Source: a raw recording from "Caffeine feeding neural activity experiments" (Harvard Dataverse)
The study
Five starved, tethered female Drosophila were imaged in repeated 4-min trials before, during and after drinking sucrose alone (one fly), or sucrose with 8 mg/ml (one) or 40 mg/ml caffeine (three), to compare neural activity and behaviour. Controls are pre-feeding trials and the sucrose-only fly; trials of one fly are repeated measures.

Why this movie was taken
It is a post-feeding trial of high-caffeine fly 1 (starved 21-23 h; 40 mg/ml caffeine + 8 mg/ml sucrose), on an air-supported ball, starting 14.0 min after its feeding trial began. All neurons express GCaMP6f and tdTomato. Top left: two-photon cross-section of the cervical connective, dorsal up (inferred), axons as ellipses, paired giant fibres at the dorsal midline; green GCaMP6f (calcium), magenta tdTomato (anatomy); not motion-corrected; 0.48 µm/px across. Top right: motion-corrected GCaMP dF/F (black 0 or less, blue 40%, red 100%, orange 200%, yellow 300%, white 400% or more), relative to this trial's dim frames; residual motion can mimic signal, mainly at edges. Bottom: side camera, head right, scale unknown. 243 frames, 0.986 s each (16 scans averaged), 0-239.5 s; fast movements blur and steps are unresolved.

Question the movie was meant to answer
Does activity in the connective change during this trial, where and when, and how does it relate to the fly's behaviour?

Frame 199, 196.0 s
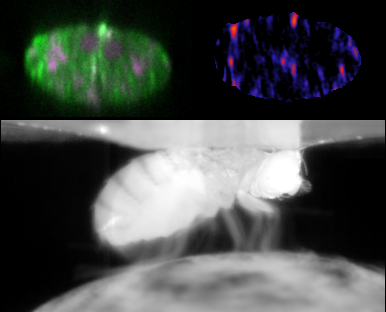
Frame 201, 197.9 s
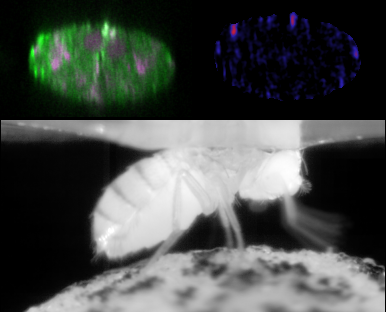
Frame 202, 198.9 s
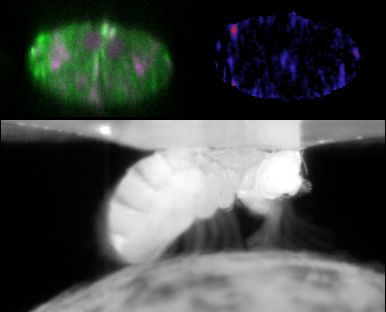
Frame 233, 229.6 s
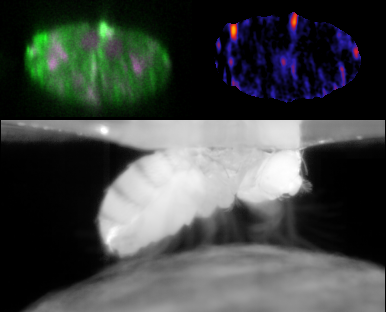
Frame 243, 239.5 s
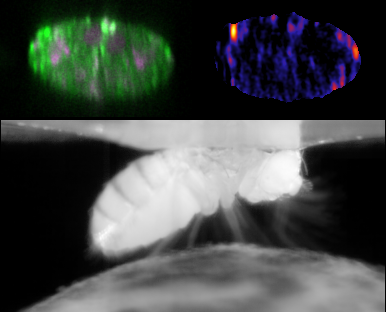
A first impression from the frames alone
A dorsolateral axon is gated by body configuration rather than by movement vigour. Seen: the dorsolateral axon is silent at 206-215 s and again by 233 s, with the abdomen curled, the proboscis out and the legs and ball still blurring. It recovers as the abdomen extends, reaching about 350% at 239.5 s. The same silence occurs near 74, 99, 106 and 122 s. The dorsal midline axon fires in several of these silent phases, so a total loss of signal cannot explain them. Inference: the axon may carry a posture, proboscis or motor-mode signal, or be inhibited during a competing motor programme. Counterexamples are 201.9-202.9 s (curled but active), 217.7 s (proboscis lowered but active) and 111.8 s (extended but silent). A small depth shift of the neck could still remove one axon selectively.

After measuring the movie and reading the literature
Neck axon pair pauses while legs move
In a fly that had drunk caffeine, a mirrored pair of bright spots at the sides of the neck nerve goes quiet during some periods of active leg movement, but abdomen bending does not explain it and neck movement during imaging may account for part of the pattern.

The first reader saw an axon at the dorsolateral edge of the neck connective go quiet while the fly still moved, and proposed that body configuration gates it. The quiet periods are real: dF/F is near zero at 205.9-215.7 s and 232.6-235.5 s, then climbs to 1.96 in the last frame, while the midline axon fires during both silences. Raw green registered on tdTomato gives the same trace (r=0.98), and tdTomato does not drop in the silences.

Motion cannot be set aside. Lateral neck displacement follows the signal (r=0.70), also in three of four other ball movies (0.56-0.80; 0.23 in the fourth), and local red rises with it. Averaging and clipping cannot create the silence, but edge motion or depth could enlarge the contrast.

Two parts of the description change. It is not one axon: a mirror spot follows at r=0.94. And abdomen curl is not its gate here: r=0.05, with cross-validated prediction falling from 0.095 to 0.049 when curl is added. Only 4 of 17 silent runs are fully curled with the ball always moving; 8 have no curled frame. Proboscis position does predict it in this movie (partial r=-0.47), weakening to -0.22 with neck displacement and to -0.14 (p=0.10) with local red. Abdomen movement is the strongest raw correlate (r=0.51), so vigour matters.

Across four ball movies of two other flies, a lateral pair appears in 4, an independent negative proboscis effect in 0, and an independent curl effect in 1, which survives every correction. Foreleg motion predicts activity in 3 of 4, in 2 of 4 after displacement control, and not in the focal movie. Active bouts nearly always include foreleg motion (17 of 19 here), but chance is already 76%, and only 19 of 31 foreleg bouts have the pair active. Fly 2 frames show bright with forelegs forward, dark with hind legs reaching back.

I still favour a pair recruited by one type of movement and not another, at about 42%; motion contamination (25%) and a general trunk-motion signal (18%) remain close. Inhibition, cell identity, caffeine dependence and homology between flies are untested, and fly 1 had no second trial available.

The source passages I read link early fluctuations to walking and analyse late waves only. Behaviour-tuned axons, including foreleg and proboscis ascending neurons, are published (PMC10076225). What is left as new is small: a lateral pair silent in a curled, proboscis-out moving state, in one trial of one fly.

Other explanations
1) Residual neck motion or depth change contributing much of the pattern: about 25%. For: displacement r=0.56-0.80 in four of five movies; red r up to 0.75; behaviour effects shrink on correction. Against: red not reduced in silences; two discrete spots on opposite edges rise together, residual r=0.89; signal stays high at 132-135 s while the ball is nearly still. Red also follows the midline axon, so it may hold bleed-through and displacement may be a real consequence of movement; both corrections may be too strict (inference).
2) General trunk-motion signal: about 18%. For: abdomen change r=0.51. Against: silent up to 11 s of continuous movement; proboscis still adds (r=-0.46).
3) Specific gating by proboscis extension: about 8%. For: focal movie. Against: 0 of 4 other movies; p=0.10 after full correction.
4) Abdomen-posture gating as titled: about 7%. For: fly 2 after_002, surviving all corrections (-0.24, p=0.005). Against: absent in the focal movie and independent in only 1 of 4 others.

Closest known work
PMC10076225 (opened, passages), nearest: sparse ascending-axon imaging in this connective; putative left/right pairs; foreleg ANs (SS42740) active in walking, pushing and grooming; proboscis-extension ANs. Same: axons tuned to behaviour type. Differs: identified lines, classified behaviour; no axon silenced by posture in passages read. Left as new: only a pan-neuronal lateral pair that is silent in a curled, proboscis-out moving state in one trial of one fly.
PMC9605690 (opened, passages): descending populations; walking DNs dorsal, head-groom DNs mainly ventral with a lateral pair, rest DNs medial and at lateral extremities. Differs: DNs only, no abdomen-curl regressor in passages read.
PMC6197219 (opened, passages): connective imaging method; moonwalker pairs with left-right r about 0.93. Differs: identified cells.
PMC11446846 (abstract only): halting neurons; relevant only to the inhibition idea.
PMC9411199 (opened): source.

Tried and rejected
Abdomen curl as the gate: failed correlation, partial correlation and cross-validation in the focal movie, although the same measure finds the midline axon (r=0.44) and finds the pair in fly 2. Axon leaving the plane: red unchanged in silences. Lag and deconvolution did not rescue curl. My own first reading, a repeatable foreleg signal, was weakened by a check: displacement takes it from 3 to 2 of 4 other movies and to nothing in the focal one. Proboscis as a general gate: 0 of 4. In fly 2 after_002 and fly 3 after_002 proboscis even turned positive in some models (+0.23; +0.22), as in fly 3 pre after full correction (+0.32). ROI choices in other flies were made by eye from variance maps; p values use circular shifts (floor 0.005) and are not corrected for multiple tests.
PROCESSING: rows are averaged over 16 scans, so steps and fast proboscis movements are blurred; dF/F clips at 0, hiding decreases below baseline; optic-flow registration can leave edge signal. The raw-green check rules out the colour map and dF/F calculation, not edge motion or depth.

